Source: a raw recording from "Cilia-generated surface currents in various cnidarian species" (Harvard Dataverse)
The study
The authors applied concentrated suspensions of fluorescent beads to live cnidarians of many groups (corals, anemones, octocorals, hydrozoans, jellyfish and others) and filmed them to trace any flow along the surface, usually with three specimens or colonies per species. No treatments or controls are recorded.

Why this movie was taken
It is one recording of that survey, live Tripedalia cystophora (a box jellyfish) specimen #2, with 63-75 µm beads. Whether a polyp or a medusa is filmed, its orientation and the time of bead application are not recorded. Single-view magnified colour video under red fluorescence lighting: beads are bright dots, clumps or out-of-focus discs; tissue and background tints depend on the lighting; no tissue stain is recorded and cilia are not labelled. Other objects may be substrate, dish or tools. The file is the last part of a 35 s video (15.0 to 35.0 s), 300 frames 0.0667 s apart, with one frame in two kept and the image shrunk 4.5 times; µm per pixel unknown. Beads can also move by sinking, leftover flow or movements of the animal, and can stick in mucus; whole-view shifts or focus changes can come from the camera or operator.

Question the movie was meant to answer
Do beads move along the surface of this animal, and if so where, in which direction and how fast?

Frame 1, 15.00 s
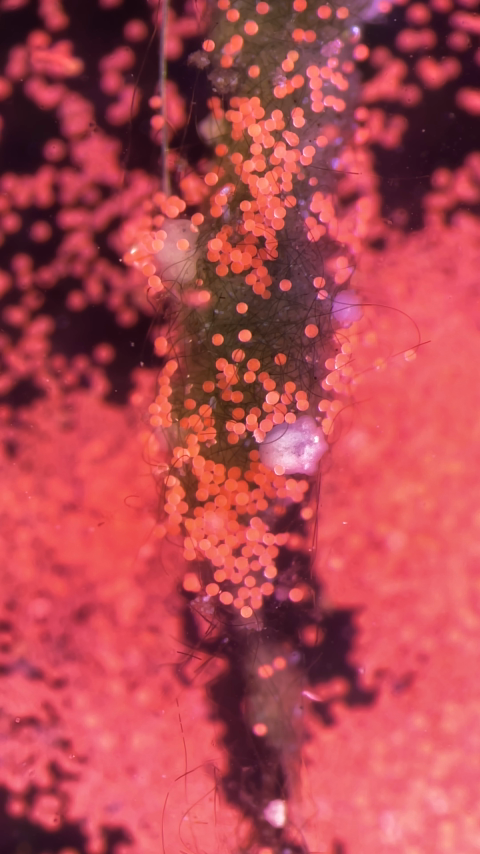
The animal is probably present as several small polyps of *Tripedalia cystophora*: pale bodies seated along an olive stem overgrown with dark filaments, which looks like algae-covered substrate rather than jellyfish tissue. By the 63-75 µm beads, the bodies are about 0.25-0.4 mm across and the stem roughly 1 mm wide, close to the 0.33 by 0.25 mm head of another box-jellyfish polyp (PMC4783009). Cubozoan polyps are sessile, two-layered sacs with a mouth ringed by tentacles armed with stinging cells; a grown *Tripedalia* polyp usually has 7-9 (PMC4105575). Epitheliomuscular cells shorten or bend the body, and in *Carukia* polyps the whole outer surface is ciliated (PMC4783009), so flow along these bodies is plausible.

The best candidate is the largest body, on the flank opposite the left-hand one. Its free end bears a ring of blunt lobes, some bright-tipped, as expected of a contracted polyp with retracted tentacles. The left-hand body shows no such crown. A thin, straight strand rising beside it could be an extended tentacle, but a fibre is equally possible. Sharp beads lie on and around the bodies; many more have settled out of focus below, and a few blurred ones overlie sharp beads, so they are probably above the stem. One frame cannot show transport; directed drift along a polyp, distinct from sinking or shared water motion, would be the evidence for it.

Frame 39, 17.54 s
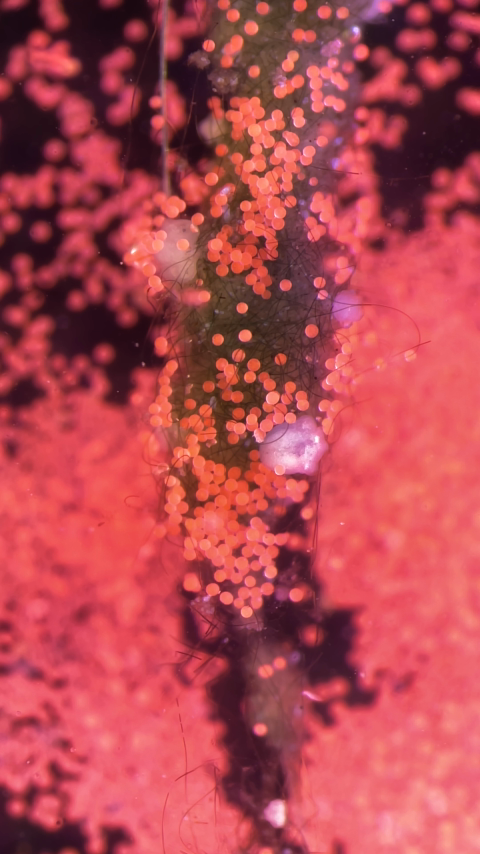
The presumed polyps do not visibly contract, bend or extend a tentacle over these 2.5 s, and their surfaces carry no bead along. Sharp beads on the left-hand body, on the lobed body opposite and among the filaments on the stem hold their places. The thin strand neither shortens nor curls, which slightly favours a fibre, although a resting tentacle could also stay still this long.

The water around them is moving at more than one level. Blurred bead clumps scattered over the whole view, including one overlapping the edge of the left-hand body's bead cluster, all slide about 12 µm sideways across the stem, away from the lobed body and toward the left-hand one, at roughly 5 µm/s. Because such distant clumps move together while sharp beads beneath stay put, they probably ride a water layer or floating film above the animals.

Tiny specks follow another pattern at about 6-10 µm/s. On both sides of the broader part of the stem most head toward its narrow end, beside the narrow part on the left-hand body's side they head the other way, and between these regions they approach the stem. Opposed directions rule out a single sinking direction and suggest slow circulation. Weak ciliary currents at the polyp walls remain possible, since settled beads may be held by gravity, filaments or mucus.

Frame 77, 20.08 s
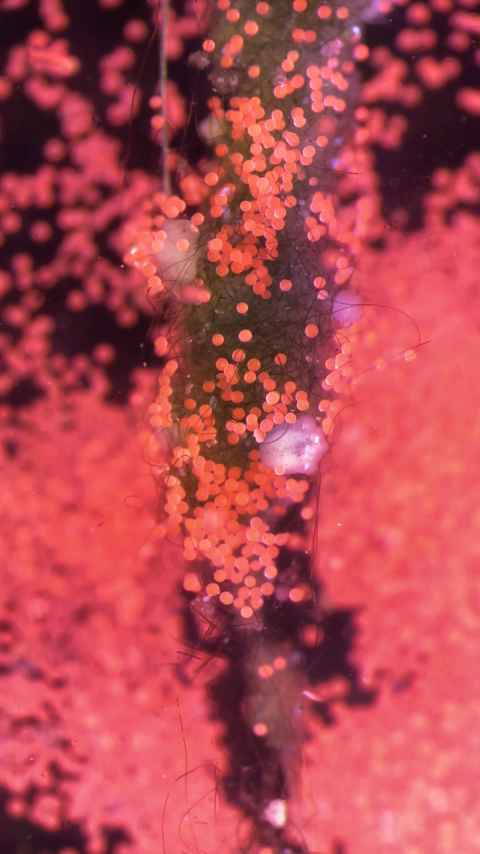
The presumed polyps remain at rest. Neither the left-hand body, the lobed body nor the others contract or bend, and the sharp beads on them keep their places, so after about 5 s there is still no visible transport along a body wall. The thin strand also stays straight and fixed.

The overlying layer has turned. Its blurred bead clumps, which had been sliding sideways, now all shift toward the stem's broad end, by about 20 µm at roughly 8 µm/s. A change of course shared by clumps millimetres apart, on both flanks and above the stem, is what a wandering residual current or floating film would produce; a polyp pumping steadily would not be expected to redirect beads across the whole view.

The tiny specks do not turn with it. Beside the broader part of the stem most still drift toward the narrow end at about 6-8 µm/s, while beside its narrow part on the left-hand body's side they drift oppositely at about 10 µm/s. They probably lie in water at another depth, sheared against the layer above. A few loose filaments near the narrow end have shifted by only about 2 µm since the start, probably swayed by that water.

Any ciliary flow at the polyp surface would have to be too weak, or too close to the epithelium, to move these large settled beads.

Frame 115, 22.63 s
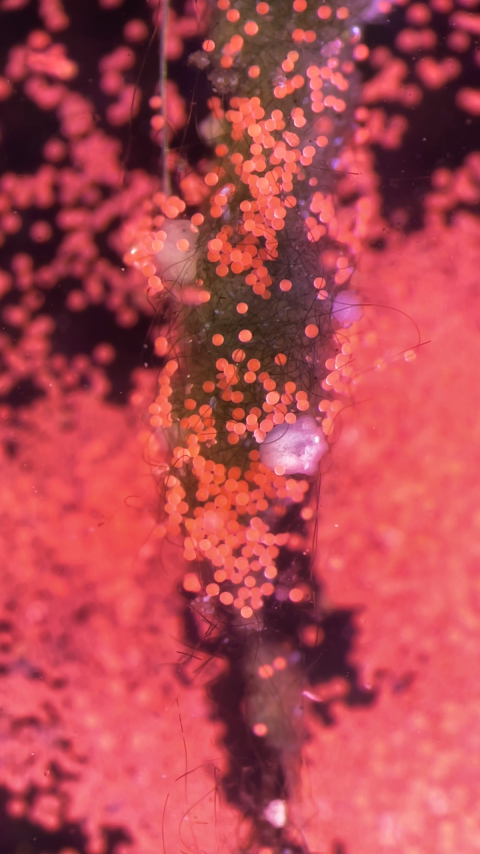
The presumed polyps stay inactive. The left-hand body, the lobed body and the others on the stem keep their outlines and the same sharp beads, so about 7.5 s have now passed without a visible contraction or any bead transport along their surfaces.

The overlying layer changes course again. More than 1 mm from the left-hand body, a bright, blurred bead clump swings back toward the stem's narrow end and slightly away from the stem, moving about 20 µm (8 µm/s) while neighbouring beads stay put. Most other blurred clumps across the view do the same more slowly, at about 4-5 µm/s, and a few hardly advance along the stem at all. Having gone first sideways, then toward the broad end and now partly back, they trace an unsteady current rather than a feeding stream with a fixed inlet.

The tiny specks keep their own steadier pattern, many heading toward the narrow end but others, lower on the left-hand body's side, heading away from it. Loose beads therefore do respond to slow water movement, while those on the polyps are probably held by mucus, filaments or contact, or are sheltered close to the wall.

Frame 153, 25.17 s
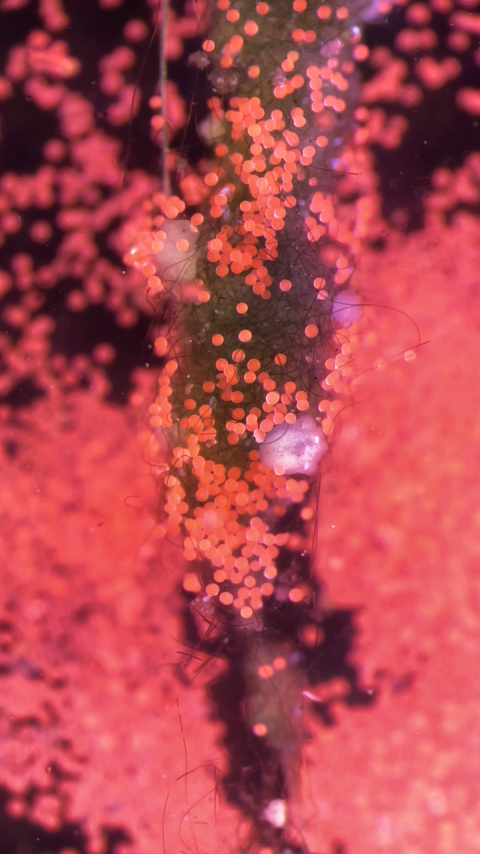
The presumed polyps remain quiescent. The left-hand body neither shortens nor visibly bends, the lobed body is unchanged, and the sharp beads on both and in the neighbouring filaments keep the same arrangement, so visible surface transport is now absent for about 10 s. The straight strand is also unchanged.

The overlying layer reverses once more along the stem. The bright, blurred clump away from the stem moves about 15-20 µm toward the stem and back from its narrow end, and most of the other blurred clumps across the view also return toward the broad end, by about 13 µm at 5 µm/s. Their sideways steps differ: clumps near the broad end edge across the stem toward the lobed body's flank, while those near the narrow end still slip the other way. The layer is therefore shearing or slowly turning, and the single clump need not be tethered or pulled by a hidden animal, because its neighbours at the same blur take part in the motion.

Many tiny specks beside the broader part of the stem continue toward the narrow end at about 6-10 µm/s, so at least two water levels move differently. Neither motion can be traced to a polyp.

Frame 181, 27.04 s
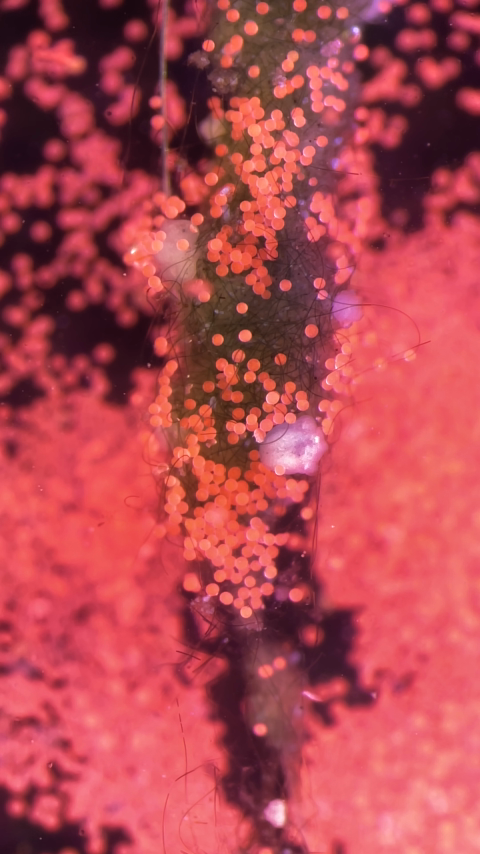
The presumed polyps stay quiescent while the water layer above them speeds up. The left-hand body keeps its outline, with no visible bend or contraction, the lobed body is unchanged and the sharp beads on both hold their places, so visible surface transport is still absent after 12 s.

Every blurred clump that can be followed across the view now slides across the stem toward the lobed body's flank and somewhat toward the broad end, by about 30 µm at roughly 17 µm/s, three times the speed before. The bright clump away from the stem shares this step, another bead enters from the margin, and the clump just beyond the left-hand body moves off the sharp bead it had been covering. That last one shows the depth order directly: a moving blurred clump uncovers a resting bead.

On the left-hand body's side the heading is toward the stem, but on the far side the same motion leads away from it. The stem is thus being passed over, not fed, and polyp pumping is unlikely. An unsteady current or drifting surface film explains the shared acceleration; a mucus thread or hidden animal would have to link clumps millimetres apart. Nearby specks still follow several paths, as expected if they lie at other depths.

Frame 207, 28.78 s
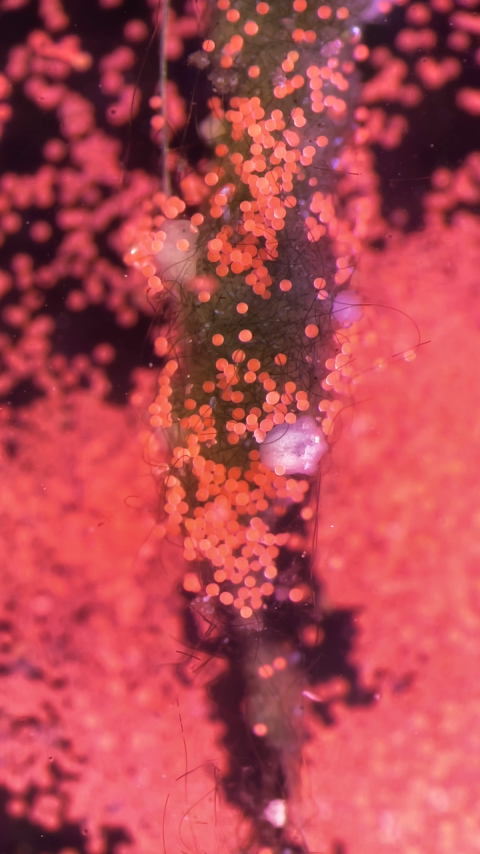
The presumed polyps remain quiescent. The left-hand body and the lobed body keep their outlines and the same sharp beads, so after nearly 14 s neither has visibly contracted or carried beads along.

The overlying layer keeps its course across the stem toward the lobed body's flank and the broad end, moving about 25 µm at roughly 15 µm/s. The bright clump on the left-hand body's side uncovers stationary beads it had overlapped, and beads at the margin follow. The blurred clumps over the stem and on its far side take similar steps, so the layer spans the animals without visibly slowing over them.

Speeds are not identical: clumps near the narrow end advance less across the stem than those near the broad end. This fits a sheared residual current or surface film better than beads drawn along by one thread. Tiny specks again go their own ways, many beside the broader part of the stem drifting toward its narrow end at about 7-10 µm/s. Nothing links the layer's motion to cilia on a polyp.

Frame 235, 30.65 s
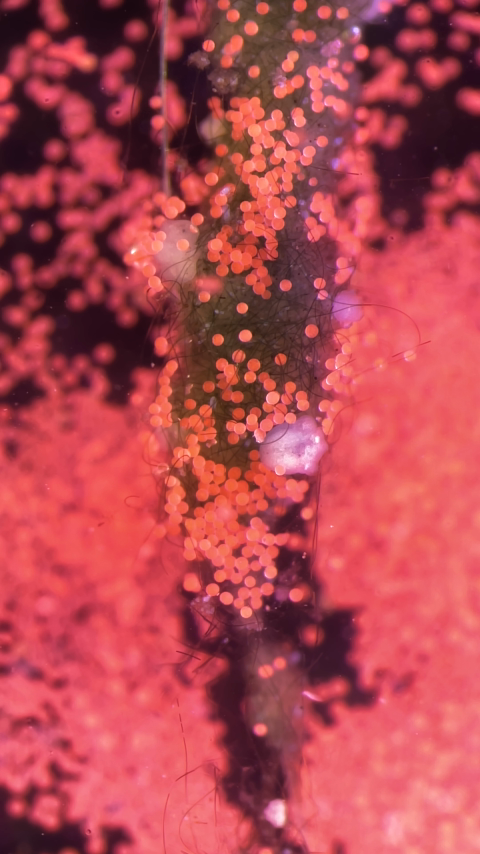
The presumed polyps remain quiescent: the left-hand and lobed bodies keep their outlines, the sharp beads on them hold their places, and the strand stays straight. That extends the absence of visible surface transport to almost 16 s.

The overlying layer now slides almost straight across the stem toward the lobed body's flank, about 29 µm at 15 µm/s, having lost its component toward the broad end. Beads entering from the margin, clumps above the stem and clumps on the far side all take part. Two small dark particles crossing stationary bead clumps move the same way by about 23-27 µm (12-14 µm/s). Separate objects moving alike above resting beads support a slowly moving water layer, or a drifting surface film; a broad, loose mucus sheet could also link them.

Such a layer can pass above the polyps without being driven by them, and it does not exclude weak ciliary flow close to their epithelium.

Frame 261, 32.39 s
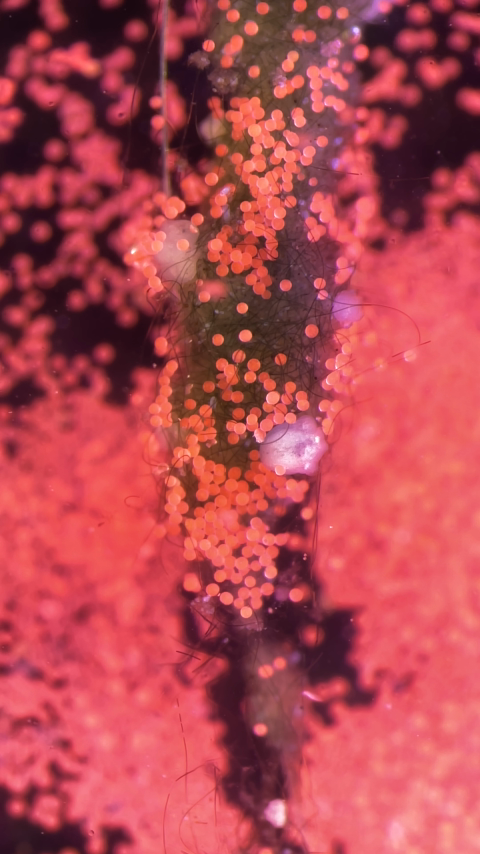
The presumed polyps remain quiescent: the left-hand and lobed bodies keep their outlines, the sharp beads on them and in the neighbouring filaments hold their places, and visible surface transport is still absent after more than 17 s.

The overlying layer turns and quickens. Blurred clumps on both flanks and over the stem advance by roughly 34 µm (about 20 µm/s, the fastest so far), diagonally across the stem toward the lobed body's flank and now toward the narrow end. Two dark particles hundreds of micrometres apart, crossing resting clumps, share the direction but cover only 21-27 µm (12-15 µm/s), so they may lie slightly deeper. Less than 2 s ago the layer had no clear component toward the narrow end; a wandering course shared over millimetres is what residual flow or a drifting film would show.

Cilia on a polyp would be expected to produce motion that is strongest beside its wall, whereas the beads there are still. Weak ciliary flow too close to the epithelium for these large beads remains untested.

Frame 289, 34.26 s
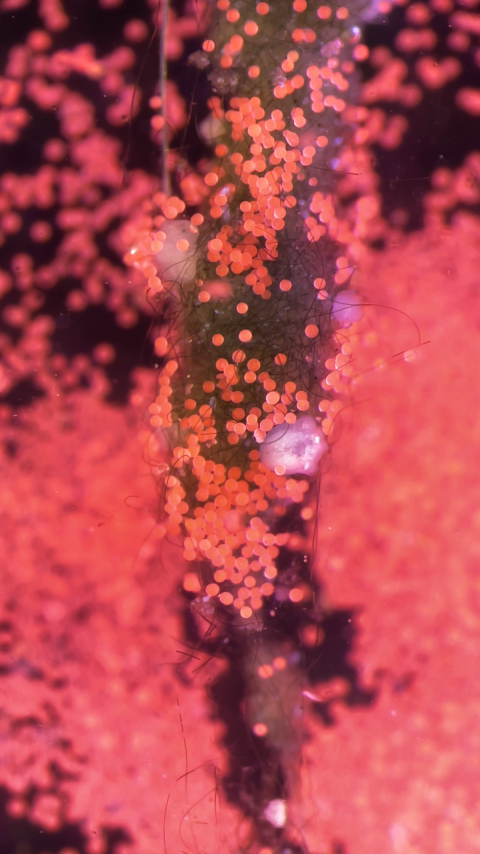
The presumed polyps show no active shape change. The lobed body keeps its outline to within about 2 µm and the strand stays straight. The left-hand body also looks unchanged, but over the 19 s so far a mark on its wall and beads at its outer edge have crept together by about 5 µm, outward and toward the stem's narrow end, while beads on the stem beside it have not. At roughly 0.25 µm/s this is probably a passive lean, perhaps under its bead load or the passing water; tissue and beads moving together is not transport along the wall.

The overlying layer slows to about 11 µm/s, its clumps moving some 20 µm almost straight across the stem toward the lobed body's flank. The particle that crossed the resting clump slips off it, moving nearly 30 µm in that direction and toward the narrow end. It now looks pale against open water, so it is probably a translucent, light-scattering grain rather than dark debris. Specks beside the broader part of the stem head partly toward the narrow end as well, so the water moves differently with depth; mucus could still link the clumps.

No polyp can be identified as the driver, though finer ciliary flow remains untested.

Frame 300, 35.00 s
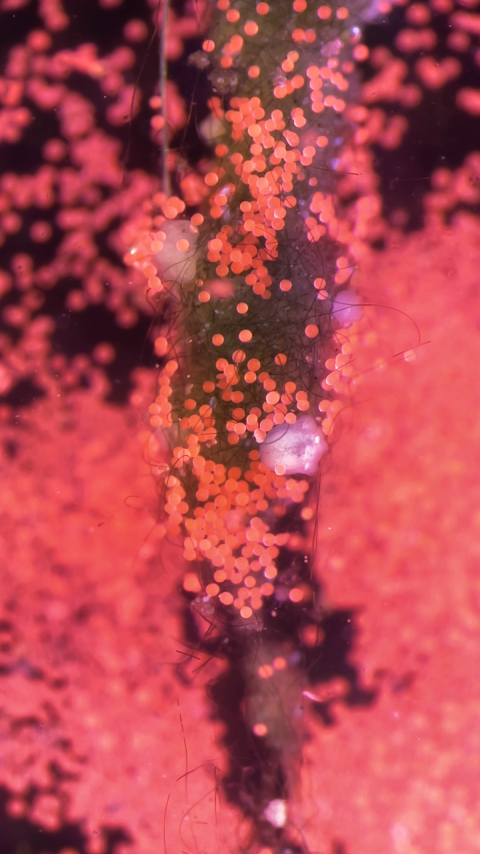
The presumed polyps are still inactive as the recording ends. Neither the left-hand nor the lobed body visibly bends or shortens and the sharp beads stay in place, so the full 20 s show no bead transport along a body wall beyond the left-hand body's slow lean of a few micrometres, shared by tissue and beads.

The overlying layer speeds up again. Beads at the margin, clumps over the stem and clumps on the far side together slide about 10-13 µm across the stem toward the lobed body's flank, at roughly 17 µm/s against about 11 µm/s before. The beads keep their spacing, and a tiny speck just ahead of the margin group takes nearly the same step, while others nearby move less and mainly toward the narrow end. Water above the resting beads, or a floating film, probably carries the first set. The rise in speed again suggests unsteady residual flow.

For the survey question, this movie shows no surface-directed transport at these bodies. Only the lobed body looks clearly polyp-like, and flow too fine to move 63-75 µm beads remains untested.

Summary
Several small pale bodies, probably *Tripedalia cystophora* polyps, sit on a stem overgrown with dark filaments. The lobed body is the best candidate: its free end bears a ring of blunt, partly bright-tipped lobes, as expected of retracted tentacles. The others, including the left-hand body, show no crown and are less certain. Cubozoan polyps move by epitheliomuscular contraction, and the whole outer surface of *Carukia* polyps is ciliated (PMC4783009). Neither contraction nor ciliary transport is visible from 15.00 to 35.00 s. The lobed body stays still to within about 2 µm; the left-hand body leans about 5 µm outward together with its edge beads.

The water moves throughout. Blurred bead clumps over the whole view, including above the stem, move together from the first seconds: sideways past the left-hand body, then toward the stem's broad end, back and forth until about 25 s, then across the stem toward the lobed body's flank at about 11-20 µm/s. They cover and uncover sharp beads that stay still. A drifting upper layer or surface film, rather than the polyps, is the likeliest carrier. Tiny specks, probably at other depths, circulate at about 6-12 µm/s, in opposite directions in different regions.

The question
The movie answers only partly, and negatively. Sharp beads on the bodies and stem mostly keep their places to within a few micrometres over 20 s, so no bead transport along a body wall is visible. Beads do move elsewhere: twelve blurred clumps on both flanks and over the stem travel about 90-170 µm each and share their changes of course. They approach the stem on one side and leave it on the other, and do so out of focus above still beads, which argues against epithelial transport. Uncertain polyp identity, heavy beads that may be held by gravity, mucus or filaments, and missing earlier footage leave weak ciliary flow untested. In the survey's recording of another specimen with 1-5 µm beads, beads stream past a body and bend around it, so smaller beads can report flow nearer the surface.

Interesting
First, widely separated clumps share direction, turns and similar speed (15.00-35.00 s), with gradual differences from broad to narrow end. This probably reflects a floating film or upper current, though a broad mucus sheet could also link them; I am fairly confident they lie above the stem. Focusing through the depth, or covering the dish to stop air-driven flow, would distinguish these.

Second, specks beside the stem on the left-hand body's side approach it steadily at about 8-10 µm/s while the layer above wanders. Slow circulation is likeliest, since specks on the far side drift away, but a weak current drawn by cilia cannot be excluded; confidence is low. Beads of about 1 µm in still water, compared with a stem whose cilia are arrested, would test this.

Third, the bodies stay compact for 20 s despite abundant beads. They could be contracted or resting polyps, and some may not be polyps. A companion recording, apparently of the same stem, shows the lobed body looking somewhat longer and smoother, which would fit a contractile polyp, though a change of viewing angle is possible. The straight strand is present there too, so a fibre is likelier than a tentacle. Prey or touch stimulation and staining for stinging cells would settle identity. Loose filaments near the narrow end also shift by about 10 µm over the movie, probably by passive swaying.

